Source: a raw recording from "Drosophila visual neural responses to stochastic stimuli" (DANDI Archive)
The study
The authors alter ion channel expression in single cell types of the fly's motion-detection circuit, and in some flies block synaptic output with tetanus toxin, to ask how the timing of excitatory and inhibitory inputs relates to the speed tuning of direction-selective T4 (light-edge) and T5 (dark-edge) neurons.

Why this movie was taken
By its label (T4T5_GC6f_Tm3) it is a genetic control, with the Tm3 driver but no manipulation; Tm3 excites T4. A living female Drosophila was imaged in the optic lobe by two-photon microscopy (930 nm). T4 and T5 express GCaMP6f, brighter when calcium rises. Left panel: fluorescence at fixed contrast. Right panel: dF/F against each pixel's 25th percentile in this clip, from -35.2% (black) to +562.8% (white), dim pixels damped. The session used visual stimuli, but what was shown and when is not stored. The clip is the first 780 of 12762 raw frames, 4 averaged per frame (about 0.31 s), 0 to 59.69 s, assuming 13 Hz (the series header says 3 Hz). Frames appear already motion-corrected, so black margins or jumps may occur; horizontal stripes or uniform flicker are probably stray stimulus light. Bleaching is uncorrected. Scale not recorded; orientation may be rotated or mirrored. No structures are labelled.

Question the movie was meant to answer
Does calcium in T4 and T5 neurons of this control fly change during the session, and if so where and when?

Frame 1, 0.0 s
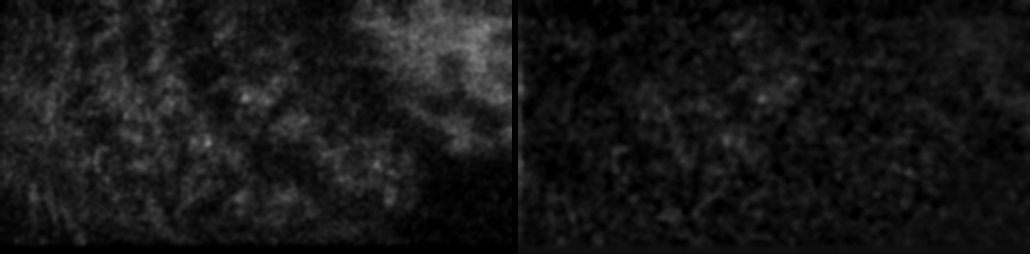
T4 and T5 neurons are the first direction-selective cells in the fly's motion pathway, and at this first frame they are near their resting calcium level. In other work, T4 dendrites in the medulla compare excitation from Mi1 and Tm3 with slower or inhibitory inputs from neighbouring columns, while T5 does the equivalent for dark edges in the lobula. Both send axons to four lobula plate layers, each tuned to one of four directions. An edge moving the preferred way aligns these inputs, depolarizes the cell and lets calcium in through voltage-gated channels, which GCaMP6f reports. With Tm3 unmanipulated here, the responses should show the circuit's normal timing.

The reporter fills a broad, patchy neuropil of fine processes and small puncta, probably T4/T5 axon terminals in the lobula plate. A denser mass beyond a dark gap could be another T4/T5 neuropil or packed cell bodies; this frame cannot decide. Resting fluorescence there reflects indicator and membrane density as much as activity, and its dF/F is indeed almost flat. A few puncta and short process-like segments in the patchy neuropil sit slightly above baseline, perhaps weak ongoing activity or photon noise. No layer or group of columns is strongly active yet.

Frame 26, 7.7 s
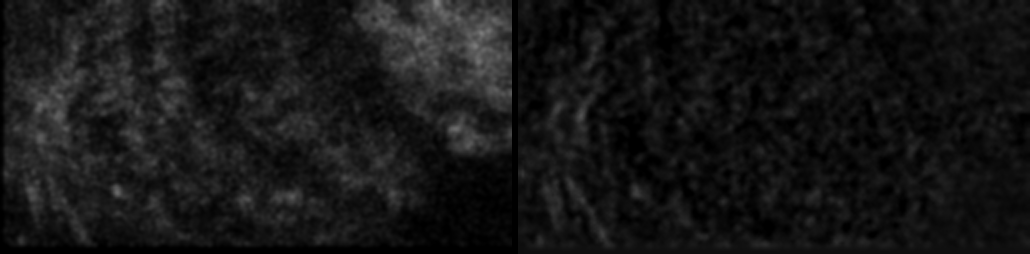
T4 and T5 neurons show one brief, local calcium rise at the start and no layer-wide response over these eight seconds. A compact terminal in the central neuropil, already raised in the first frame, reaches about 200% dF/F at 0.6 s and is nearly back down by 1.8 s, keeping its place. A few briefly depolarized boutons should behave this way, as calcium enters through voltage-gated channels and is then cleared. Thin fibres at the neuropil margin farthest from the dense mass brighten with it and fade by about 3 s.

From then until about 7.4 s almost the whole array stays near baseline, so little effective motion is probably reaching these columns. At 7.7 s short parallel segments and slanted fibres begin to brighten along the same margin. Calcium entry into T4/T5 axons could do this. A slight focal change is also possible, because different fibres stand out at different moments, but the dense mass keeps its outline and position, so nothing else points to movement. A full motion response should instead recruit neighbouring terminals within one layer.

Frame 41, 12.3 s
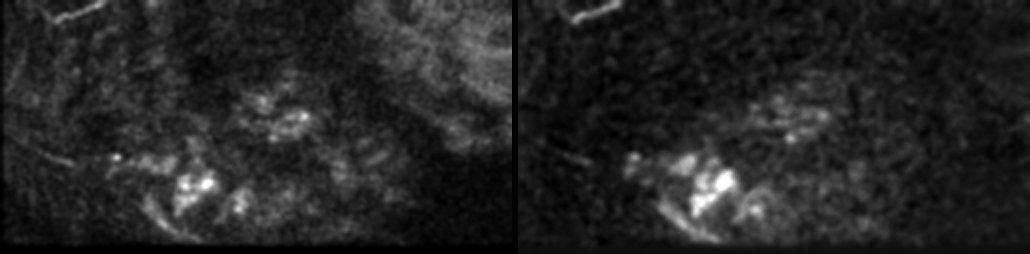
T4/T5 neurons now respond in local groups, with calcium rising in one set of neighbouring terminals after another. At 8.0–8.9 s one bouton and several fibres near the outer margin brighten and begin to fade. An oblique band in the middle of the neuropil follows: its upper part peaks near 9.5 s, its lower zigzag end near 10.2 s, and both are largely recovered by 11.1 s. At 11.4 s a separate response starts at the lower margin beside the dense mass. It involves several clusters there at 11.7 s and the next ones along the lower neuropil at 12.0 s. By 12.3 s it reaches a strong group farther toward the outer margin, with a weaker one in the centre.

Stray light in the tissue-free corner of the field has been rising since about 8.5 s, so the fly's display was probably brightening, perhaps as a light edge spread across it. Such an edge would depolarize T4 cells column by column, which fits the ordered spread since 11.4 s. The earlier oblique band may be another direction-tuned layer. The dense mass rises only slightly.

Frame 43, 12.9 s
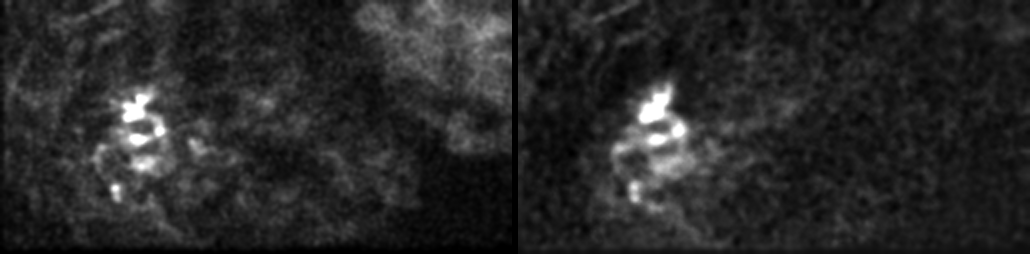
T4 and T5 terminals are now activated in sequence across adjacent parts of the neuropil, as calcium rises travel toward its upper margin and away from the group active at 12.3 s. That group falls to about half by 12.6 s, while a large terminal and two smaller ones, linked by thin neurite-like strands, brighten beside it. By 12.9 s the large terminal has faded, the smaller pair stays bright in about the same place, and a new, very strong cluster appears beyond them. The central group also decays.

Sites hold their positions while they rise and fall, and this step continues the path begun at the lower margin at 11.4 s, so a travelling calcium response explains it better than tissue sliding through the plane. The first group drops from about 370% to 195% and then 85% dF/F in successive frames, close to GCaMP6f's own decay half-time of 288 ms at 20 °C in solution (PMC5138832). A moving edge crossing successive retinotopic columns would produce this order. Stray stimulus light has stepped up since 11.7 s, which favours a light edge, and so T4 cells.

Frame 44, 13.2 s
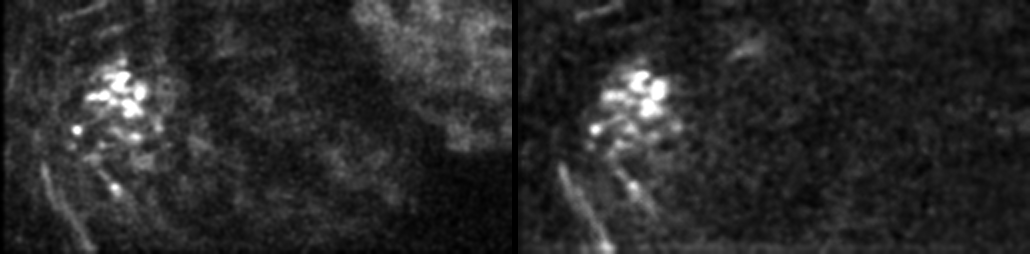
T4 and T5 terminals carry the response one more step toward the upper edge, and the activity now occupies a wider set of separate boutons. Terminals that were near baseline at 12.9 s jump to about 370% dF/F, the new cluster of 12.9 s stays near its peak, and the linked pair below falls to about a third of its level. The active group is therefore made of several very bright varicosities, with dimmer puncta scattered below them, some joined by thin neurites. Probably several neighbouring columns are depolarized together, their boutons loading with calcium through voltage-gated channels, while the central group has nearly returned to baseline.

The centre of activity has moved in one consistent direction since 11.4 s, from the lower margin near the dense mass to the outer side of the neuropil and then upward. The dense mass has meanwhile kept its place, so a response passing from column to column is the best reading. A long, smooth fibre appears at the neuropil margin beside a beaded one. These could be axons of the active cells, although a small focal change could also expose them.

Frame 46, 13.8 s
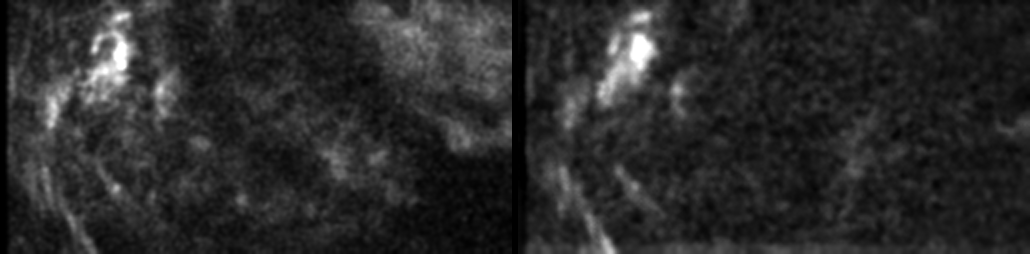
T4 and T5 terminals near the upper edge reach their peak as those below them recover, so the response is still advancing. At 13.5 s the separate boutons give way to one compact, very strong patch. By 13.8 s the lower part of that patch has dropped to less than half, while its upper end has risen from about 70% dF/F at 13.2 s to more than 500%. An edge leaving one set of retinotopic columns and reaching the next would do this. The activity has now covered most of the neuropil's outer side, from the lower margin to the upper edge, in about 2.4 s.

Weaker activity persists in two flanking patches, one toward the outer margin and one in the column nearer the dense mass, so neighbouring terminals are also driven. The long fibre and the beaded one keep their places, which argues against wholesale tissue movement and leaves them as plausible axons of responding cells. The active boutons change shape between frames, as expected when different cells are recruited, although a small focal change cannot be excluded. Most of the remaining neuropil stays near baseline.

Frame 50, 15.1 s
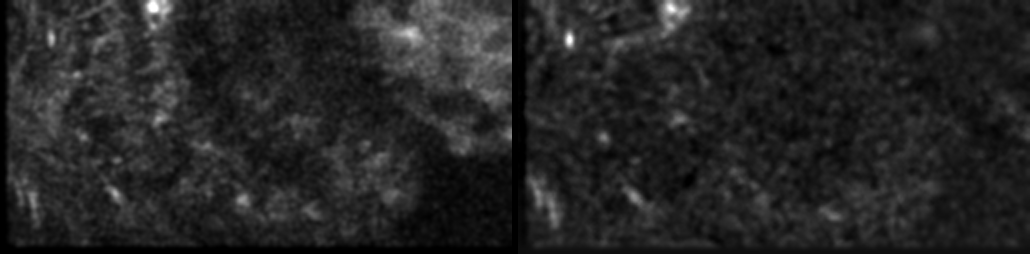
T4 and T5 terminals of the strongly active group return close to baseline within about a second, so the sweep ends as a brief transient. The upper patch falls from more than 500% dF/F at 13.8 s to about 150% at 14.5 s and 65% at 15.1 s, the gradual loss expected when depolarization ends and calcium is buffered and pumped out. The flanking terminals in the column nearer the dense mass hold their calcium through 14.2 s before fading, so neighbouring columns were probably driven slightly out of step.

A compact spot at the very upper edge brightens from 14.5 s and is still strong at 15.1 s, as is a tiny one near the outer margin. They lie at the end of the sweep's path, so they are probably the last boutons reached. The long smooth fibre gives way to short parallel segments, so some refocusing is likely at that margin.

A compact site inside the dense mass has also risen to about 80% dF/F since 13.8 s. It may be a cell body or a bouton cluster taking up calcium more slowly than the terminals.

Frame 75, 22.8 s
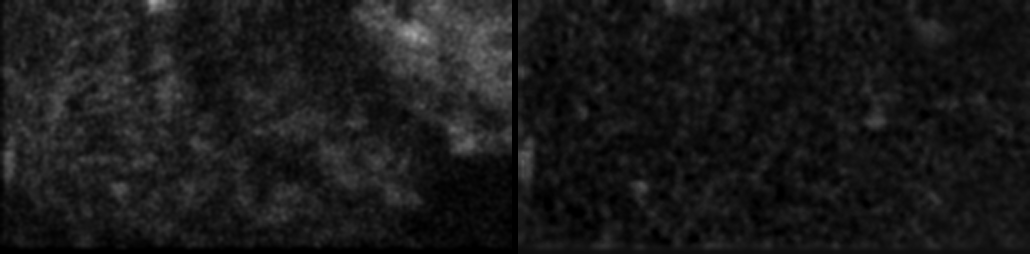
T4 and T5 neurons return to a mostly quiet state, with a few small, local exceptions. The upper-edge and tiny outer spots peak near 15.1–15.4 s, lose much of their signal by 16.3 s and are near baseline by 17.5 s, in place, as boutons do when depolarization ends. A small central group is weakly raised between 15.7 and 16.9 s.

The compact site inside the dense mass climbs to about 190% dF/F at 16.3 s and decays over several seconds, still near 80% at 19.4 s. That is far slower than any terminal. In other work T4 and T5 cell bodies lie in the lobula plate cortex (PMC6797552), so this may be one cell body accumulating and slowly clearing calcium, although bouton clusters are not excluded.

From 18.8 s a few terminals across the dark gap brighten to about 200% at 19.7 s and then weaken, leaving a faint spot at 22.8 s. They outlast the sweep's boutons and recruit no neighbours. Stray light stayed high and steady until about 20 s, so no edge was probably crossing the display when they rose and they may be spontaneously active.

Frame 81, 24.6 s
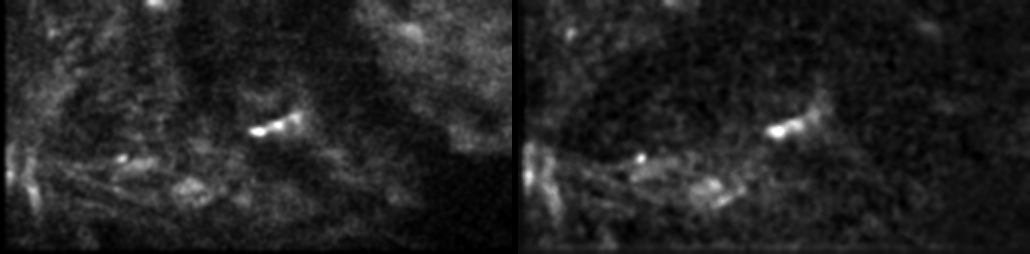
T4 and T5 terminals are responding again, and calcium rises appear in successive parts of the neuropil, progressing away from the side nearest the dense mass. A small group at the lower margin brightens at 23.4 s and strengthens at 23.7 s. By 24.0 s it gives way to two neighbouring groups, one farther along that margin and one deeper in the neuropil. The marginal activity continues outward through 24.6 s, while a beaded process, probably a row of boutons, becomes very bright in the central neuropil at 24.3 s and stays so.

An edge sweeping across retinotopic columns could depolarize terminals in this order, and the two tracks might belong to different direction-tuned layers. The start and the direction repeat the response that began at 11.4 s, which makes chance flicker or tissue drift unlikely. This time stray stimulus light is falling, from about 21 s, so the display is probably darkening behind a dark edge moving the same way. T5 cells would then carry this response, whereas T4 cells probably carried the earlier one. Fibres also emerge at the outer margin, and may be axons of active cells or processes coming into focus.

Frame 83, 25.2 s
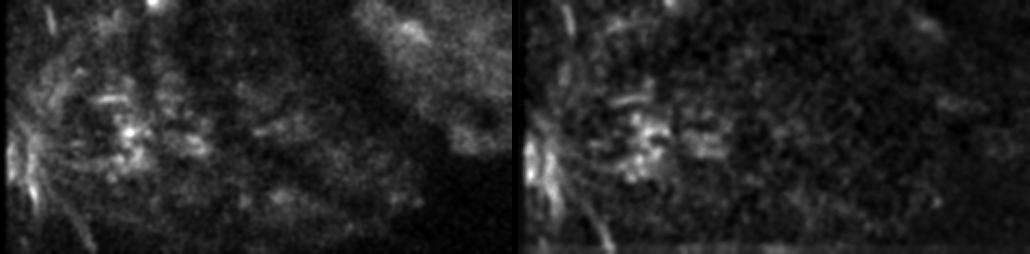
T4 and T5 terminals near the outer margin are now strongly recruited, while the groups active just before recover. By 24.9 s the central beaded process has dropped to a faint trace and the lower-margin group has dimmed. A branched, very bright cluster appears where only one bouton stood out at 24.6 s, with a thin neurite running from it to the fibres at the outer margin. This is probably the terminal arbor of one or a few cells with its axon, suggesting that at least some marginal fibres are T4/T5 axons entering the neuropil.

Two weaker groups rise alongside, one above and one nearer the dense mass, so the outward spread is not a single clean front. By 25.2 s the main arbor has fallen to moderate puncta, while its neighbours persist. Losing roughly half its signal in 0.3 s is compatible with GCaMP6f, whose fluorescence halves in about 0.3 s at 20 °C in solution (PMC5138832), so the turnover can reflect real calcium recovery. New fibres at the margins still leave room for some focal shift.

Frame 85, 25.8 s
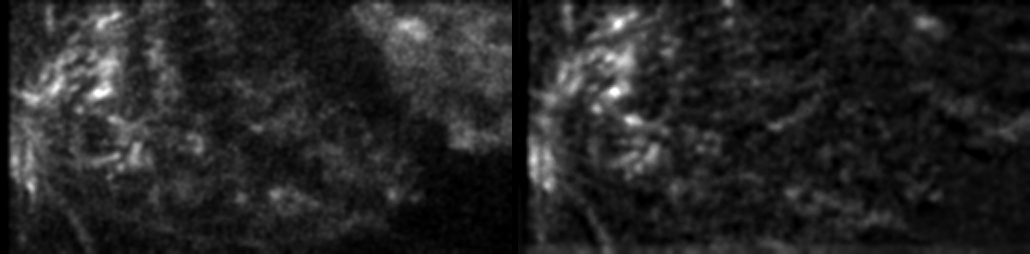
T4 and T5 terminals next along the outer neuropil margin are now recruited, and the response widens toward the upper edge as the earlier arbor recovers. At 25.5 s calcium jumps within one frame in two compact sites just above that arbor, probably boutons of one or a few strongly depolarized cells. By 25.8 s both have dimmed but keep their places, while an arc of short, slanted processes and boutons above them brightens moderately, with another group near the upper edge. The neighbouring group nearer the dense mass fades as well.

A stimulus reaching successive retinotopic columns could explain this order, though several layers may be involved. The slanted processes converge on the marginal fibres, strengthening the idea that these include T4/T5 axons. The two persistent sites favour real calcium entry and decay; paired dark and bright edges on the dense mass suggest a small tissue shift, which could make the wider recruitment look more abrupt.

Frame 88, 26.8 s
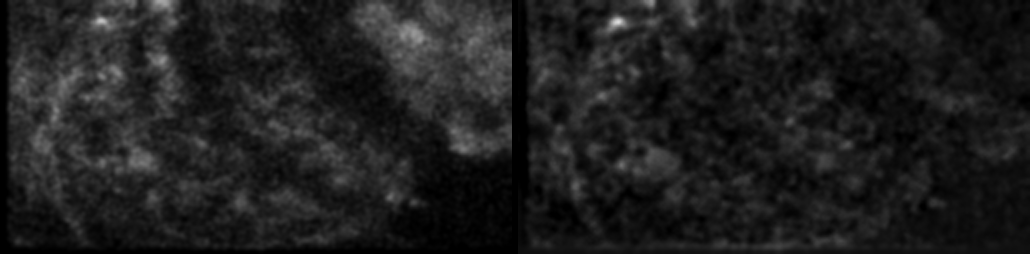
T4 and T5 terminals along the outer margin recover within about a second, while the last activity is held at the upper edge, continuing the order in which these groups were recruited. The arc of slanted processes and the two compact sites dim clearly by 26.2 s and are near baseline by 26.5 s. The upper-edge bouton cluster stays strong at 26.2 s and is still raised at 26.8 s, with a weaker neighbour appearing beside it from 26.5 s. Probably the drive has left most of these columns, so calcium entry stops and buffering and extrusion clear it, while columns at that edge are reached last.

The marginal fibres blur and vanish by 26.5 s, and a smooth curved process replaces them by 26.8 s. Refocusing therefore probably contributed to their loss, which weakens my use of them as evidence for active T4/T5 axons. The remnant of the earlier arbor, in contrast, keeps its place and fades gradually, as real calcium recovery would.

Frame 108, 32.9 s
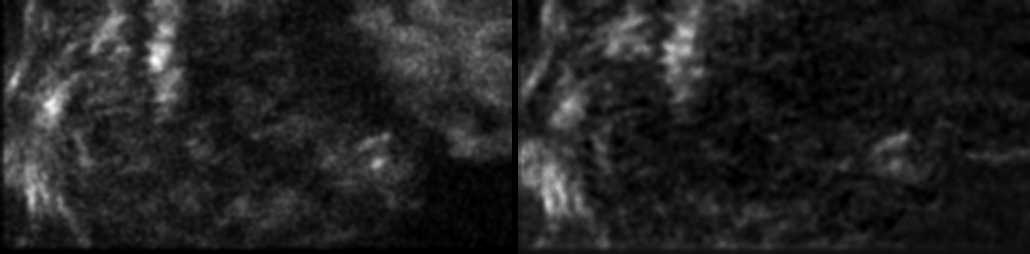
T4 and T5 neurons are mostly quiet for about five seconds, then calcium rises at several separate sites by 32.9 s. Boutons at the upper edge, the last part of the previous sweep, lose their signal slowly until about 29 s. The remnant of the earlier arbor brightens again at 27.7 s but is near baseline by 28.9 s, probably because a few boutons were briefly depolarized again. A curved marginal fibre stays visible for several seconds and a short process is lit from about 28.6 to 31.1 s, so little of the array is being driven. Stray light stays low and steady here, so the display was probably uniformly dark.

The quiet ends at 32.3–32.6 s, when a cluster beside the dense mass rises and a beaded column at the upper edge reaches about 130% dF/F; the column is brighter still at 32.9 s. Bright parallel processes appear at the outer margin at the same time. They may be axons joining the response, although the tissue shifts slightly in this frame. The column's growth over two frames favours calcium entry into T4/T5 terminals.

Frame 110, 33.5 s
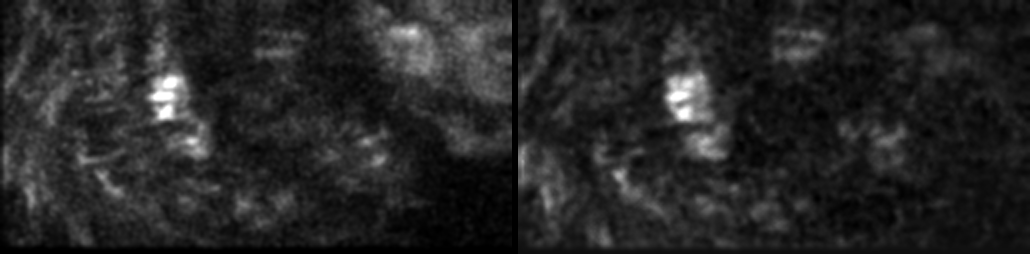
T4 and T5 terminals in the beaded column now respond strongly, and the calcium rise moves along the column from the upper edge deeper into the neuropil. By 33.2 s the column's middle and lower boutons go from moderate or weak to very bright. By 33.5 s the upper part has faded and the middle stays strong, while a new group lights up just beyond the lower end. Probably neighbouring retinotopic columns are depolarized in turn by a moving edge. This runs away from the upper edge, whereas the responses that began at 11.4 and 23.4 s ended there, so the edge has probably reversed direction. Stray stimulus light is rising again from about 32.9 s, which suggests a light edge, and so T4 cells.

The marginal fibres dim as the column strengthens, so refocusing alone cannot explain the rise. A weaker pair of bands appears near the upper edge at 33.5 s.

The dense mass also responds: its side nearest the neuropil rises by about 65% dF/F between 32.9 and 33.5 s, and its compact site nearly doubles in fluorescence. Cell bodies taking up calcium could do this.

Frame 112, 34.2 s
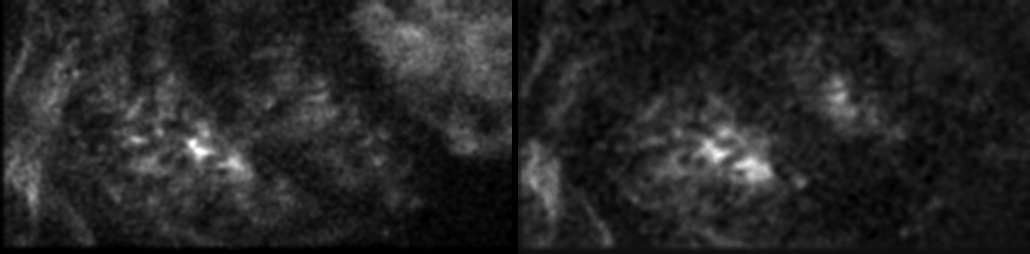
T4 and T5 terminals carry the response further from the upper edge, and a weaker second track now advances the same way. By 33.8 s the column's middle boutons have dropped steeply, while the group beyond its lower end reaches a very bright peak with a thin neurite leading from it. By 34.2 s that peak is moderate, and a new bouton group is strong farther along, toward the side of the dense mass. In parallel, the weak bands near the upper edge extend deeper at 33.8 s and give way to a brighter group deeper still, so they were probably local activity rather than refocusing.

Two tracks shifting together suit one moving edge reaching matching retinotopic columns in two layers, though separate edges are possible. The middle boutons lose more than half their signal in 0.3 s, about what GCaMP6f allows once drive ends, and the dense mass holds its position, so tissue movement need not be invoked. The rise in the dense mass is already subsiding slowly, over seconds rather than fractions of a second. A faint general rise in the dimmest tissue may be partly stray stimulus light.

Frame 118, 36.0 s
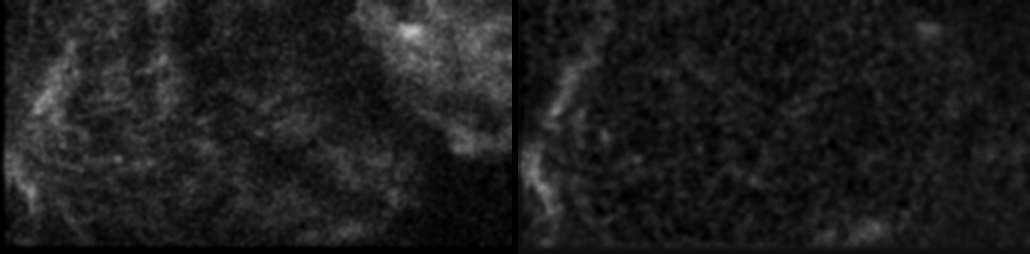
T4 and T5 terminals complete the sweep, then most of the array returns to baseline within about a second. From 34.2 to 34.8 s the two active groups advance together toward the lower neuropil margin and the dense mass, with earlier boutons fading as later ones fill with calcium. By 35.1 s the first track is only a diffuse trace, while the second keeps a loose ring of boutons that shrinks to a small remnant at 35.4 s.

This shared progress, about two and a half seconds from the upper edge, is the clearest case yet for one moving edge driving two retinotopic maps, perhaps in different layers. It reverses the order of the responses that began at 11.4 and 23.4 s, as expected if the edge now moves the other way. The edge has probably left these columns, ending calcium entry.

A lower-margin site brightens at 35.7 s and persists, perhaps a late-driven column. The marginal fibres stay bright while terminals are quiet, so they do not simply track this response. The compact site in the dense mass is still about twice its resting fluorescence at 36.0 s, long after the terminals have recovered, which suits slow clearance from a cell body.

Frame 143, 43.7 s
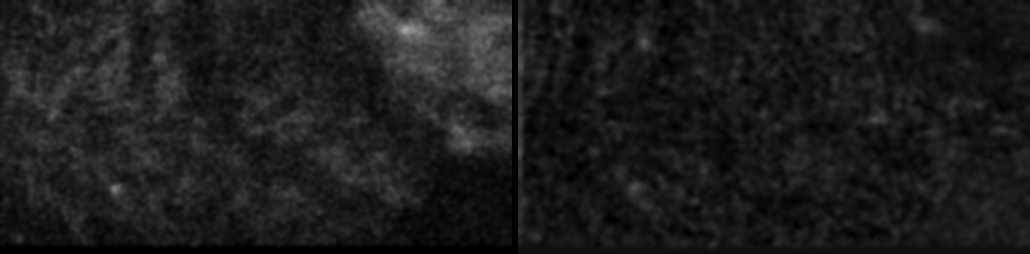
T4 and T5 neurons settle into a quiet period of about eight seconds, with most terminals near baseline and no ordered recruitment like the 33–35 s sweep. Stray stimulus light climbs until about 38 s and then stays high and flat, so the display was probably uniformly bright, with no edge crossing these columns for most of this time.

The lower-margin site is lost by 37.2 s, so it was at most a brief late response. The marginal fibres break into short segments by then and are gone by about 40 s. Their slow fade could be lingering calcium in axons or a gradual focal change; the dense mass keeps its shape and place, so movement is not clearly shown.

One small bouton-like site in the lower neuropil is raised from about 40.3 s, holds near 150% dF/F at 41.5–42.8 s and is weaker by 43.7 s. That outlasts the stimulus-like transients, suggesting repeated calcium entry in a single terminal, perhaps spontaneous. A faint site near the upper edge appears by 42.5 s. The compact site in the dense mass falls from about twice its resting level at 36 s to roughly a third above it by 38 s and remains slightly raised at 43.7 s.

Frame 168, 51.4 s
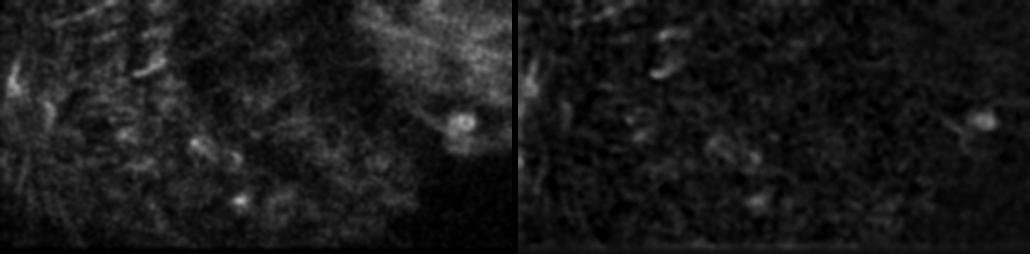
T4 and T5 terminals leave the quiet period with another response in the order of the 33–35 s sweep. The beaded column lights up at the upper edge at 44.6–44.9 s; by 46.2 s calcium is raised deeper along it and in a very bright second-track group, and by 47.1–47.4 s mainly in terminals at the lower margin and near the dense mass. One moving edge crossing both maps again fits. Stray light falls from about 44 s, so this is probably a dark edge and T5 cells. Ordered sweeps have now begun at 11.4, 23.4, 32.6 and 44.6 s, two in each direction, as a repeated stimulus would produce.

The column brightens again at 48.3–48.9 s, with a strong bouton cluster where marginal fibres end, so those fibres may be T4/T5 axons. This second activation has no clear direction, and most of it fades by 50.2 s.

In the dense mass's lower lobe a ring with a thin process brightens gradually from about 49.5 s, reaching about 140% dF/F at 51.4 s in a fixed place. This is probably a cell body with its neurite taking up calcium, although some refocusing is possible.

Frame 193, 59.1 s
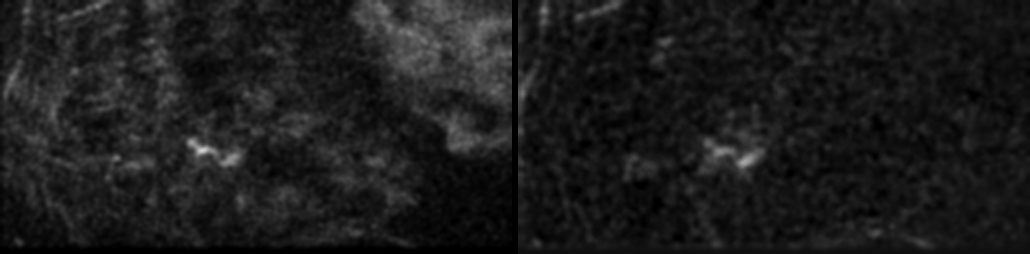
T4 and T5 terminals stay mostly quiet until about 56 s, then mount another multi-site response. In the quiet phase a small cluster beside the dense mass brightens at 52.9 s, and a weaker one flickers there near 54–55 s. At 56.6 s calcium rises first in bouton clusters near the dense mass, at the lower margin and near the outer fibres. By 57.8 s a zigzag terminal and an oblique band are very bright in the central neuropil, with weaker activity in the upper part of the beaded column. The band fades first, and at 59.1 s the zigzag terminal stays strong in the same place.

The band and the zigzag terminal are the sites that responded at 9–11 s, with the band again recovering before the zigzag, and stray light is again rising. The same phase of a repeated stimulus, about 48 s later, probably drives the same cells.

The outer-margin fibres are bright from about 53 to 57 s while most terminals are quiet, and keep changing form, so refocusing may contribute there. The ring in the dense mass fades gradually in place, halving by 52.6 s and lingering faintly to about 56 s, as slow calcium clearance from a cell body would.

